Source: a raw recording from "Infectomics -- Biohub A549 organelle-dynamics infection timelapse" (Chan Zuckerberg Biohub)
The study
A collection of 3D live recordings of human lung adenocarcinoma A549 cells carrying fluorescent reporters, made on the Mantis label-free and light-sheet microscope to follow organelle and marker dynamics with and without flavivirus. With this marker there are 45 dengue fields (five wells) and 9 uninfected fields (one well). Fields of one well can overlap, so they are not independent replicates.

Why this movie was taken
It is one dengue field (MOI 5), not chosen for what it shows, and may be uneventful. Left: fluorescence, green = G3BP1 (cytosolic; gathers in stress granules), magenta = pAL40, a viral infection reporter. From general knowledge, not the record, such sensors are anchored in the endoplasmic reticulum and enter the nucleus once the viral protease cuts them. Right: label-free phase of the same field, one plane. 67 frames, 30 min apart, 5 to 38 h after infection (archive's clock); 0.227 µm per pixel. Fluorescence is a projection that may not span the whole cell depth, gamma 0.7, fixed contrast; bright parts can saturate. Bleaching, drift and focus are uncorrected.

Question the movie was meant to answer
Do the distributions of G3BP1 and the reporter, and the cells' shape and number, change over time after dengue virus is added, and if so when and in which cells?

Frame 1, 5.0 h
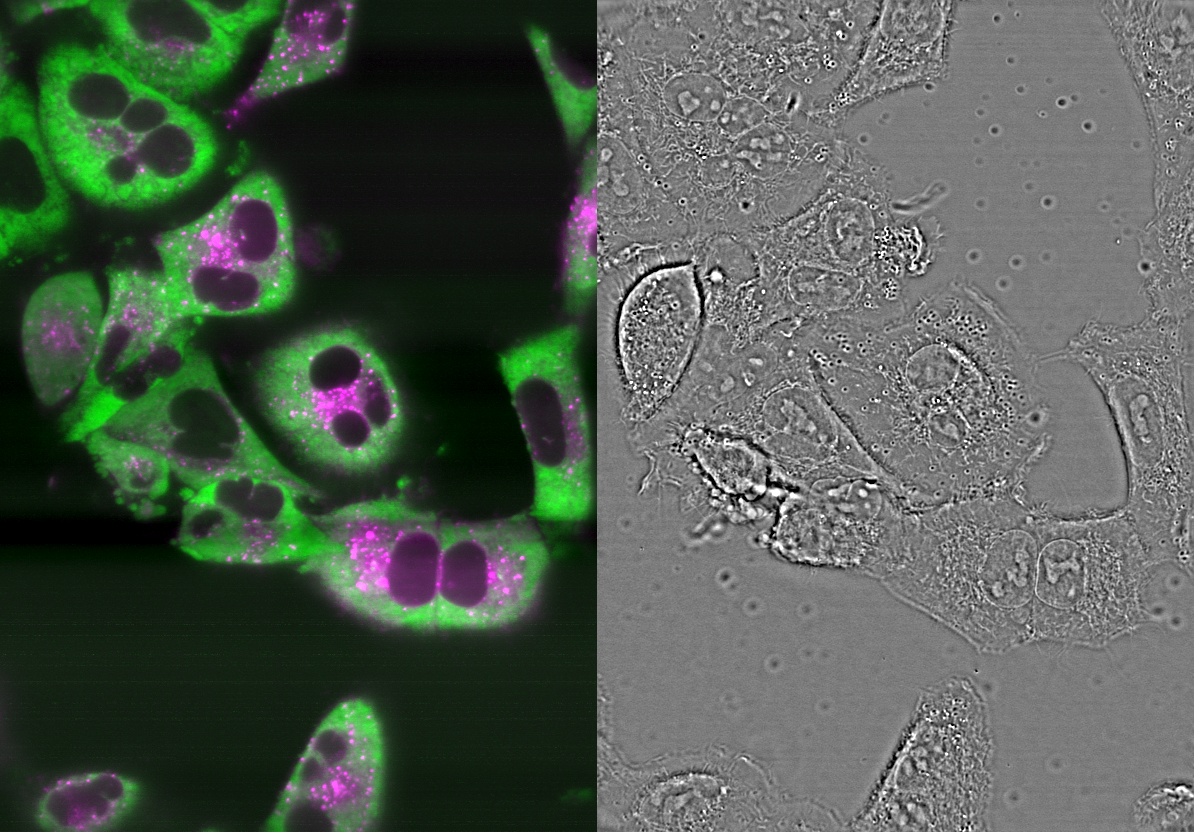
These A549 cells carry two readouts of a dengue infection. G3BP1 is an RNA-binding protein that normally stays dispersed in the cytosol. When translation initiation stalls, it condenses with untranslated mRNA into stress granules, a response that dengue and related flaviviruses often dampen in other work [PMC8857493]. Dengue translates its RNA genome at the ER into one polyprotein, which the viral NS2B3 protease helps cut. If pAL40 works like similar sensors, that protease should also free it to enter the nucleus. The movie therefore tests whether protease activity, stress granules and cell damage appear, and in which cells.

At 5 h the cells look largely unstressed. G3BP1 fills the cytoplasm smoothly, with no clear granules, and most cells exclude it from their nuclei; the smooth oval cell at the cluster's edge shows no nuclear void, so it may be in mitosis. The reporter sits mostly in puncta beside the nuclei rather than in an ER-like network, so some may be held in Golgi, lysosomes or aggregates. Most nuclei are dark. The two abutting cells have faintly reporter-positive nuclei, which could be early cleavage, but high expression or out-of-focus light could do the same.

Most cells are spread, with distinct nucleoli in phase; several have multiple or lobed nuclei. A few are compact or ragged, which could be division as easily as stress. These shapes precede any clear reporter shift, so they are not evidence of viral damage.

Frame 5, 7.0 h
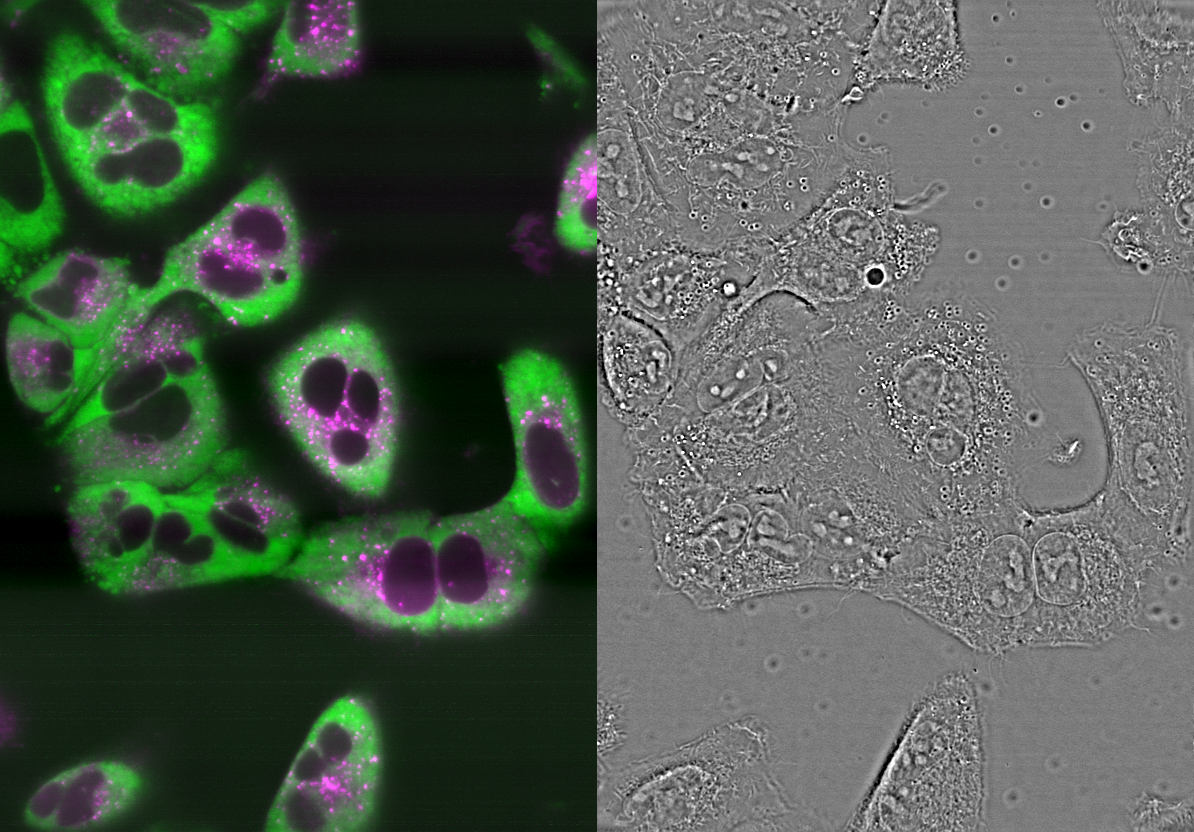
Cell division, rather than viral damage, dominates this interval. The smooth oval cell at the cluster's edge was probably in mitosis at 5 h, because G3BP1 filled it without a nuclear void, as expected once the nuclear envelope has broken down. By 5.5 h two small blebbing cells lie in its place. By 6 h both have nuclei that exclude G3BP1 again, and they then flatten against their neighbours. The blebbing probably reflects cortical contraction and re-adhesion after cytokinesis, not apoptosis.

The compact, ragged cells below them also spread quickly by 5.5 h, with lobed nuclei, so they were probably finishing an earlier division.

G3BP1 remains diffuse, without clear granules. Reporter puncta scatter in the trinucleate cell, probably by organelle trafficking. The abutting pair's nuclei stay faintly positive without a clear rise, giving no new evidence of protease activity.

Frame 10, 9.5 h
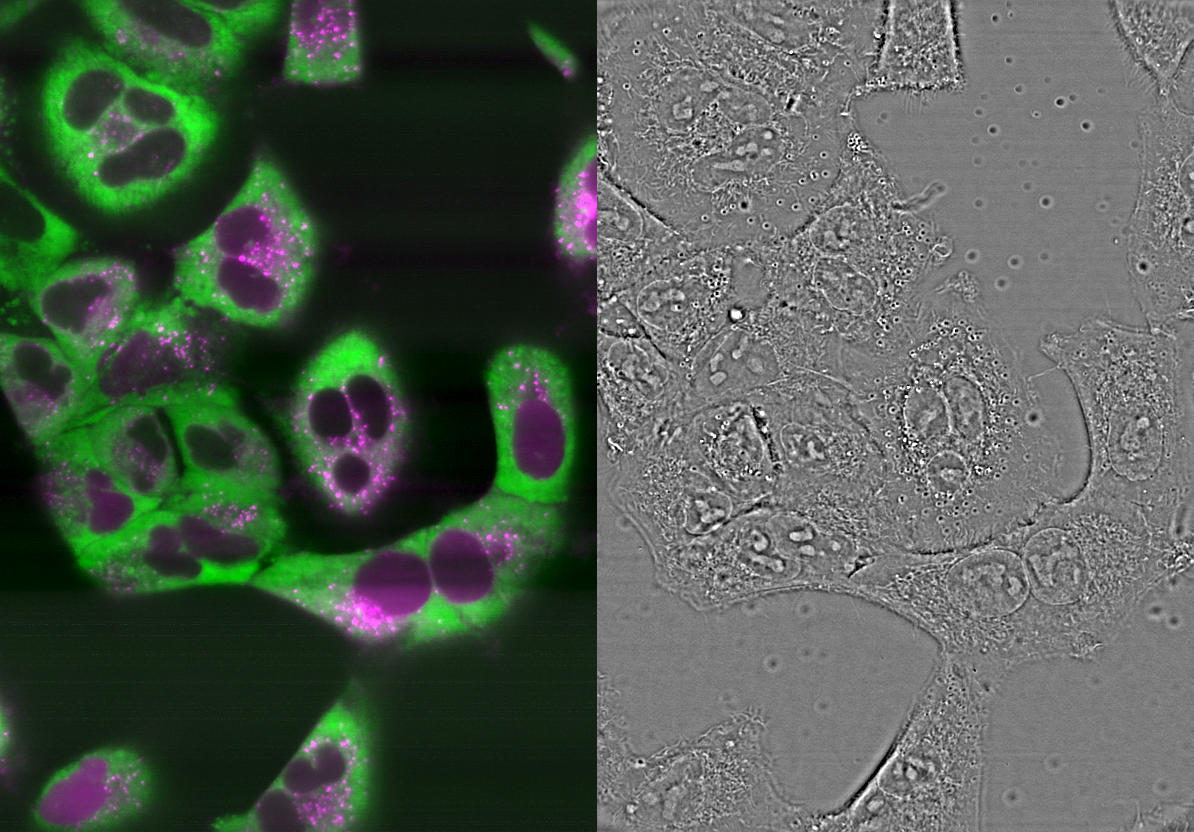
The reporter is now building up in the nuclei of some cells, the first change in this field that looks like viral protease activity. The isolated cell below the cluster leads: its nucleus brightens steadily from about 7 h and about doubles in displayed signal by 9.5 h. The elongated cell beside the abutting pair follows from about 8 h, more weakly. In the pair itself the left nucleus begins to brighten only around 9 h and the right one has barely changed. A lobed nucleus in the lower cluster also rises slightly. The trinucleate cell keeps dark nuclei despite many puncta, so reporter-laden organelles alone do not explain the signal. Cleavage is the likely cause, though rising expression or leakage remains possible. The staggered onset probably reflects differences in viral entry or early translation.

The cell cycle continues alongside this. A large cluster cell rounds up at 8.0 h with G3BP1 filling it, splits by 8.5 h and forms two nuclei that exclude G3BP1 by 9.0 h.

G3BP1 stays diffuse even in reporter-positive cells, which remain spread, so protease activity, if present, precedes any visible stress granules or damage.

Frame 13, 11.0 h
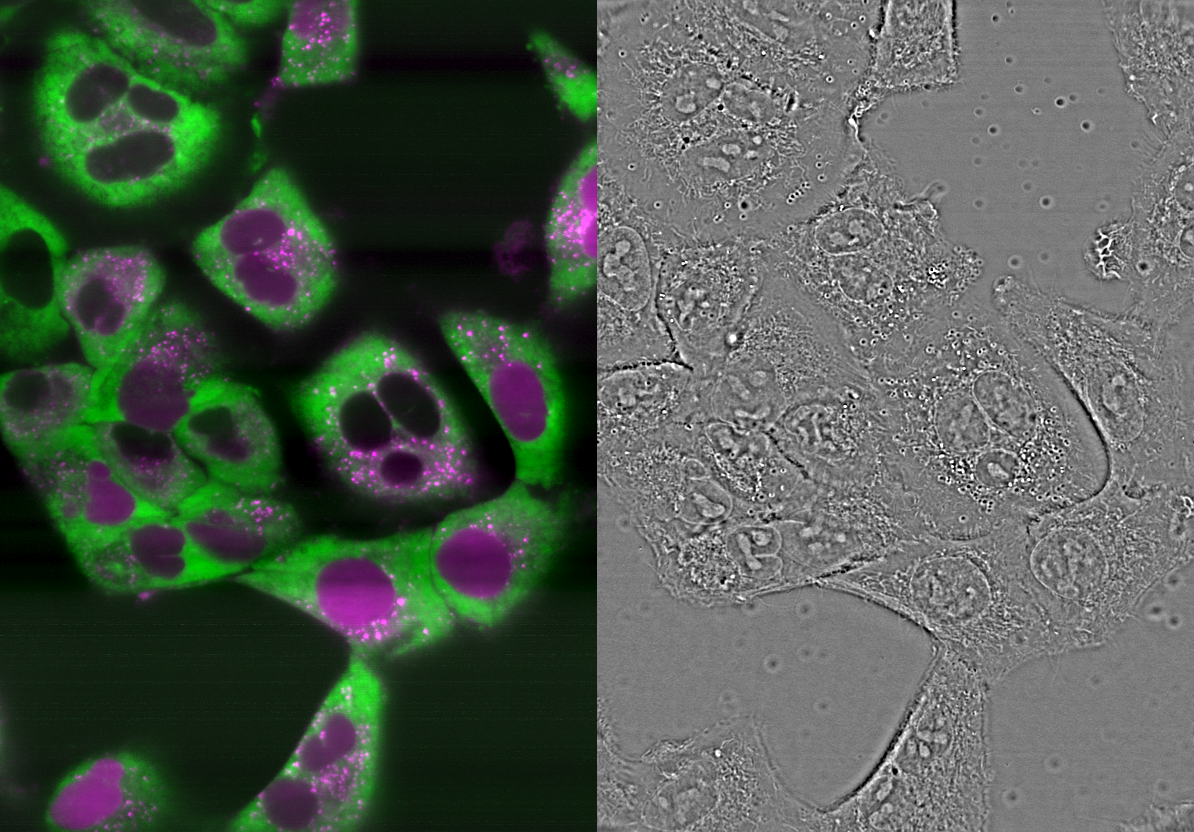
Nuclear reporter accumulation is strengthening and spreading, consistent with viral protease acting in more cells. The abutting pair, the elongated cell beside them and the isolated cell keep bright nuclei. Both nuclei of the binucleate cell above the trinucleate one brighten gradually, as do several in the lower cluster and the cell below the pair. Uneven illumination bands make small differences unreliable. The trinucleate cell still has dark nuclei, so it probably has little protease activity so far, although poor sensor release could look the same.

In the left cell of the pair, the dense perinuclear reporter patch loosens into fewer, distinct puncta. Trafficking or turnover could explain this, and it does not show that the puncta supply the nuclear signal. The pair's nuclei move apart as each cell shifts.

G3BP1 stays diffuse and reporter-positive cells remain spread, so there is still no visible stress-granule response or damage. At the upper edge, a cell rounds with retraction fibres at 10.0 h, blebs, then respreads by 11.0 h, probably another division.

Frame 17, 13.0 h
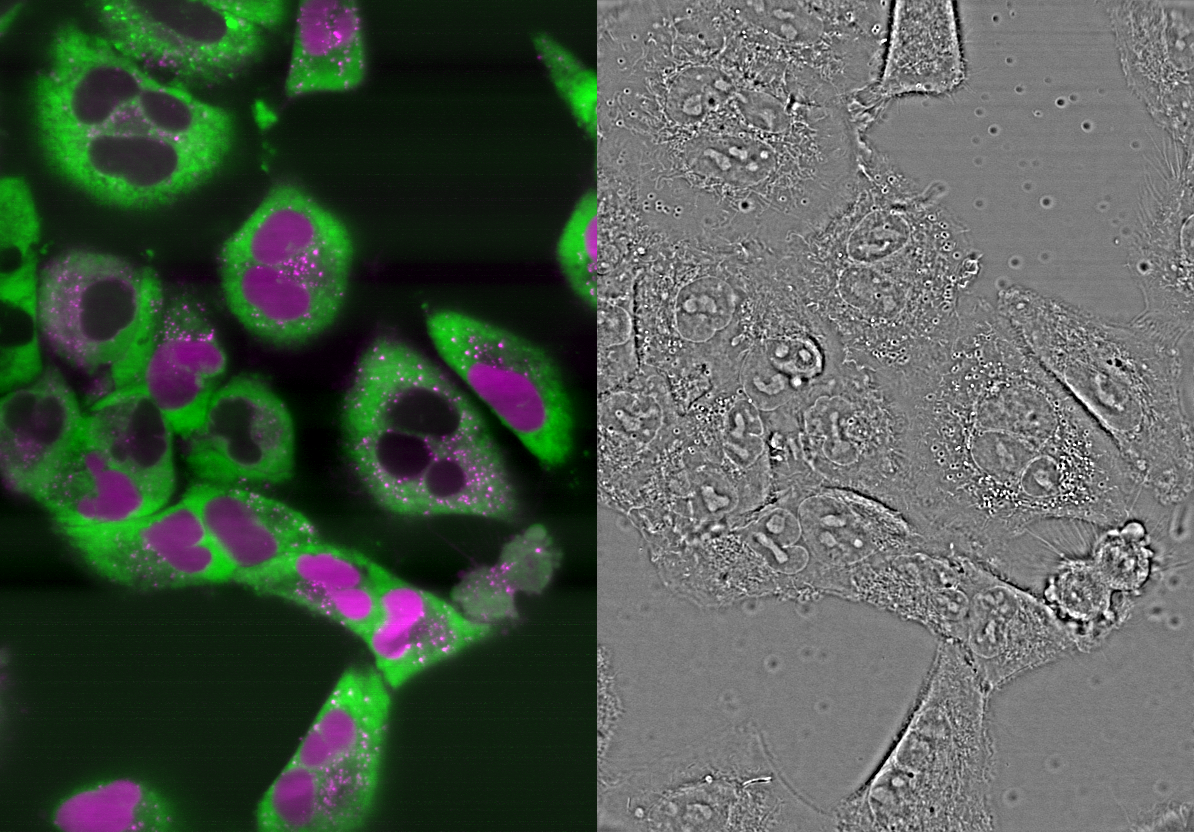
Both cells of the abutting pair enter mitosis, so nuclear reporter accumulation has not stopped them dividing. In the left cell at 11.5 h, reporter and G3BP1 mix across the cell with no nuclear boundary, indicating nuclear-envelope breakdown. Two daughters appear by 12.0 h, and reporter concentrates strongly in their nuclei by 12.5 h, before they spread with lobed nuclei. The right cell rounds and loses its nuclear signal by 12.5 h, then becomes two blebbing lobes tethered by retraction fibres at 13.0 h. This is probably cytokinesis rather than apoptosis; nuclear reformation would confirm it.

This release and rapid return suggest a soluble, re-imported reporter pool. The daughters' brighter nuclei need not mean more cleavage, because compact nuclei concentrate signal.

G3BP1 condenses for the first time at 13.0 h: the dim-nucleus cell at the upper edge, diffuse at 12.5 h, suddenly holds many bright foci, probably stress granules. It shows little nuclear reporter, so this first response does not mark the cells with most apparent cleavage. Other cells, including the large multinucleate one below it, keep G3BP1 diffuse.

Elsewhere, nuclei of the elongated and binucleate cells brighten further. One cluster cell compacts around a brighter, indented nucleus, possibly from crowding or early stress. The trinucleate cell's nuclei stay dark.

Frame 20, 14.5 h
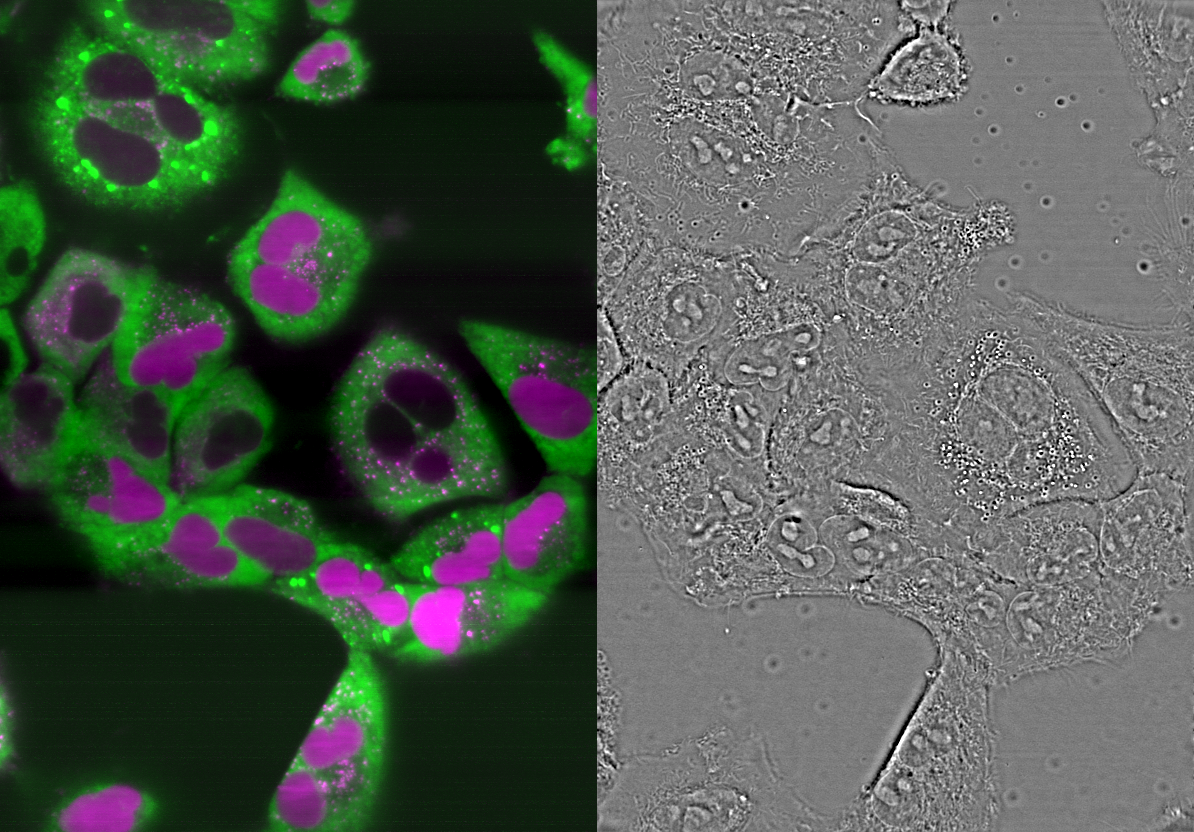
G3BP1 condensation is now spreading to more cells, so several appear to be assembling stress granules. The upper-edge cell, the first to form foci, still holds bright ones at 13.5 h, and these are fewer and smaller by 14.5 h. The large multinucleate cell below it, diffuse at 13.5 h, gains foci at 14.0 h that enlarge by 14.5 h. Stalled initiation could release mRNA for G3BP1 to condense with; in other infections, PKR sensing of double-stranded RNA does this through eIF2α, but nothing here identifies the trigger.

Granules do not track simply with the reporter: the multinucleate cell's nuclei stay dark, whereas granules appear at 14.5 h among the reporter-bright daughters of the abutting pair. Many other positive cells, and the central trinucleate cell, keep G3BP1 diffuse.

The right pair cell did complete division: by 13.5 h both daughters spread with reporter-filled nuclei. At the upper edge, a reporter-positive cell rounds at 13.5 h, loses its nuclear boundary and regains a bright nucleus by 14.5 h, probably also mitosis.

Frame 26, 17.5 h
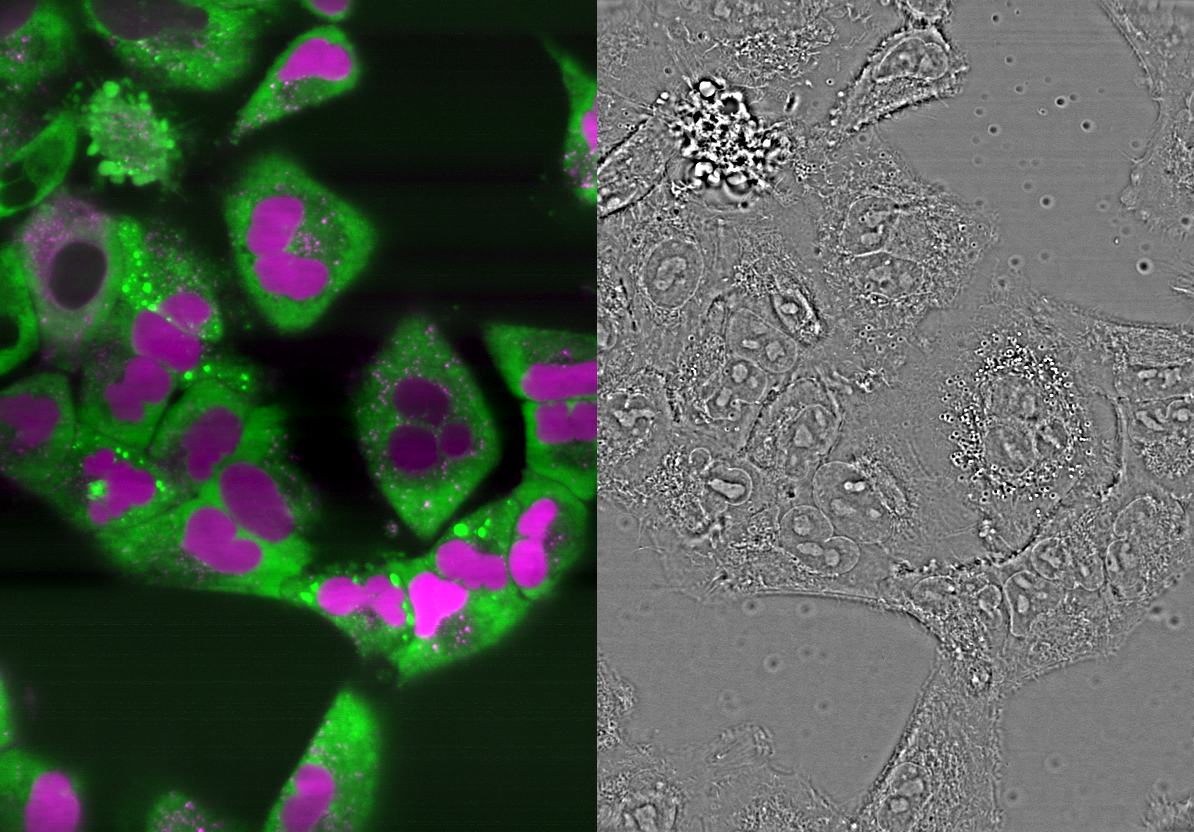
The large multinucleate cell in the upper cluster, which kept prominent G3BP1 granules until 16.0 h, collapses by 16.5 h into a shrunken mass of blebs and trailing fibres. It stays that way at 17.5 h with no nuclei re-forming, so death, probably apoptotic, fits better than mitosis. Its nuclei never clearly filled with reporter, so infection is not shown to be the cause, and one sequence cannot show that granules lead to death.

G3BP1 condensation also spreads to reporter-positive cells. A lobed-nucleus cell in the lower cluster gains foci from about 16.0 h, and a cell above it suddenly has many at 17.5 h. Granules persist among the pair's daughters, which remain spread, so condensation need not kill within about 3 h.

Meanwhile, reporter rises in several formerly dim cluster nuclei and, faintly, in the trinucleate cell, suggesting delayed protease activity there. The elongated cell loses its nuclear signal at 16.0 h, divides by 16.5 h, and its daughters regain it by 17.0 h, again supporting re-import.

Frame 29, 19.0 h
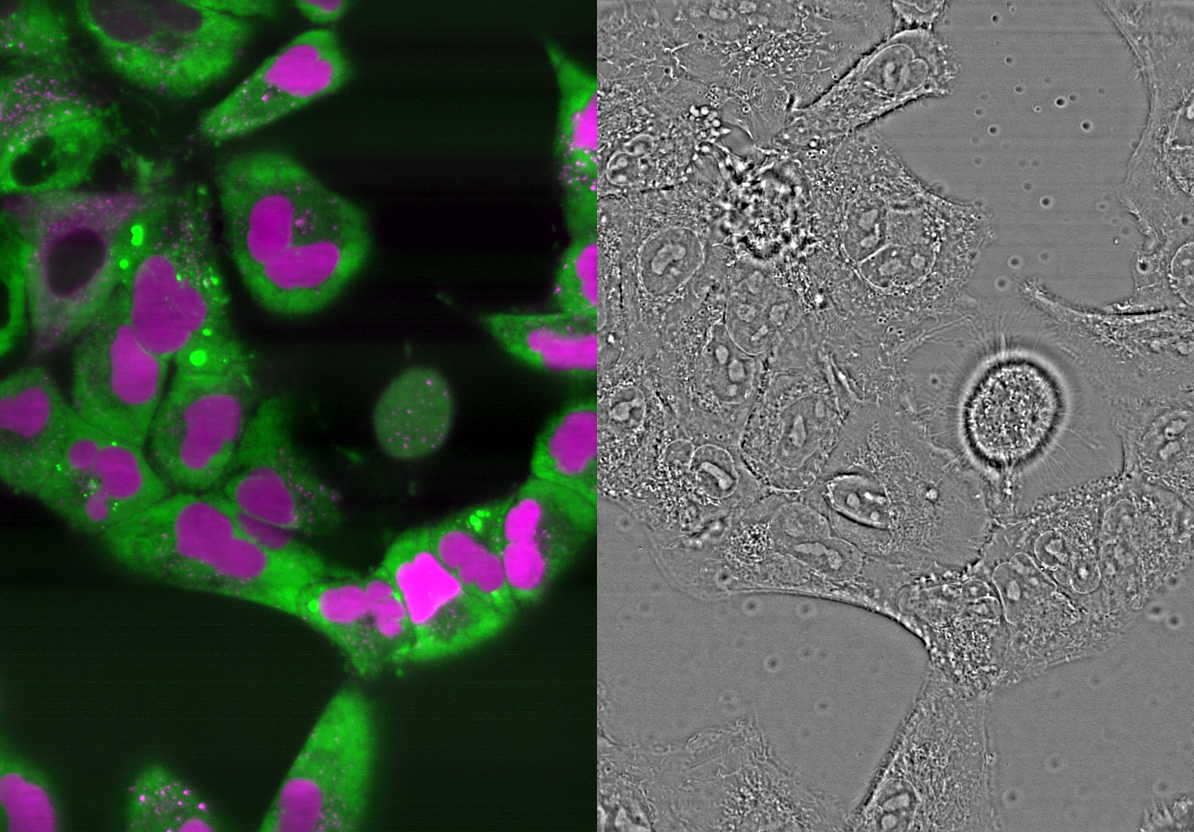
The central trinucleate cell has probably entered mitosis. Its organelles begin dispersing at 18.0 h while all three nuclei are still intact. By 18.5 h it has rounded smoothly, the nuclear boundaries are gone and G3BP1 is paler only at the centre, where chromosomes and spindle may lie. At 19.0 h it is tighter still, held by retraction fibres. Its dimming may partly reflect rounding beyond the projected depth. The lack of blebs argues against the kind of death seen earlier, but division is not yet shown, and three nuclei could make it multipolar.

The collapsed cell loses almost all its G3BP1 between 18.0 and 19.0 h while its debris persists in phase, suggesting membrane rupture after apoptosis.

G3BP1 condensation is reversible: foci in the lower-cluster lobed cell largely dissolve by 19.0 h, and those in the pair's daughters diminish. The upper cell instead keeps fewer, larger granules, probably by fusion. Nuclear reporter persists throughout, so granules come and go independently of it, perhaps as translation recovers or the virus suppresses them.

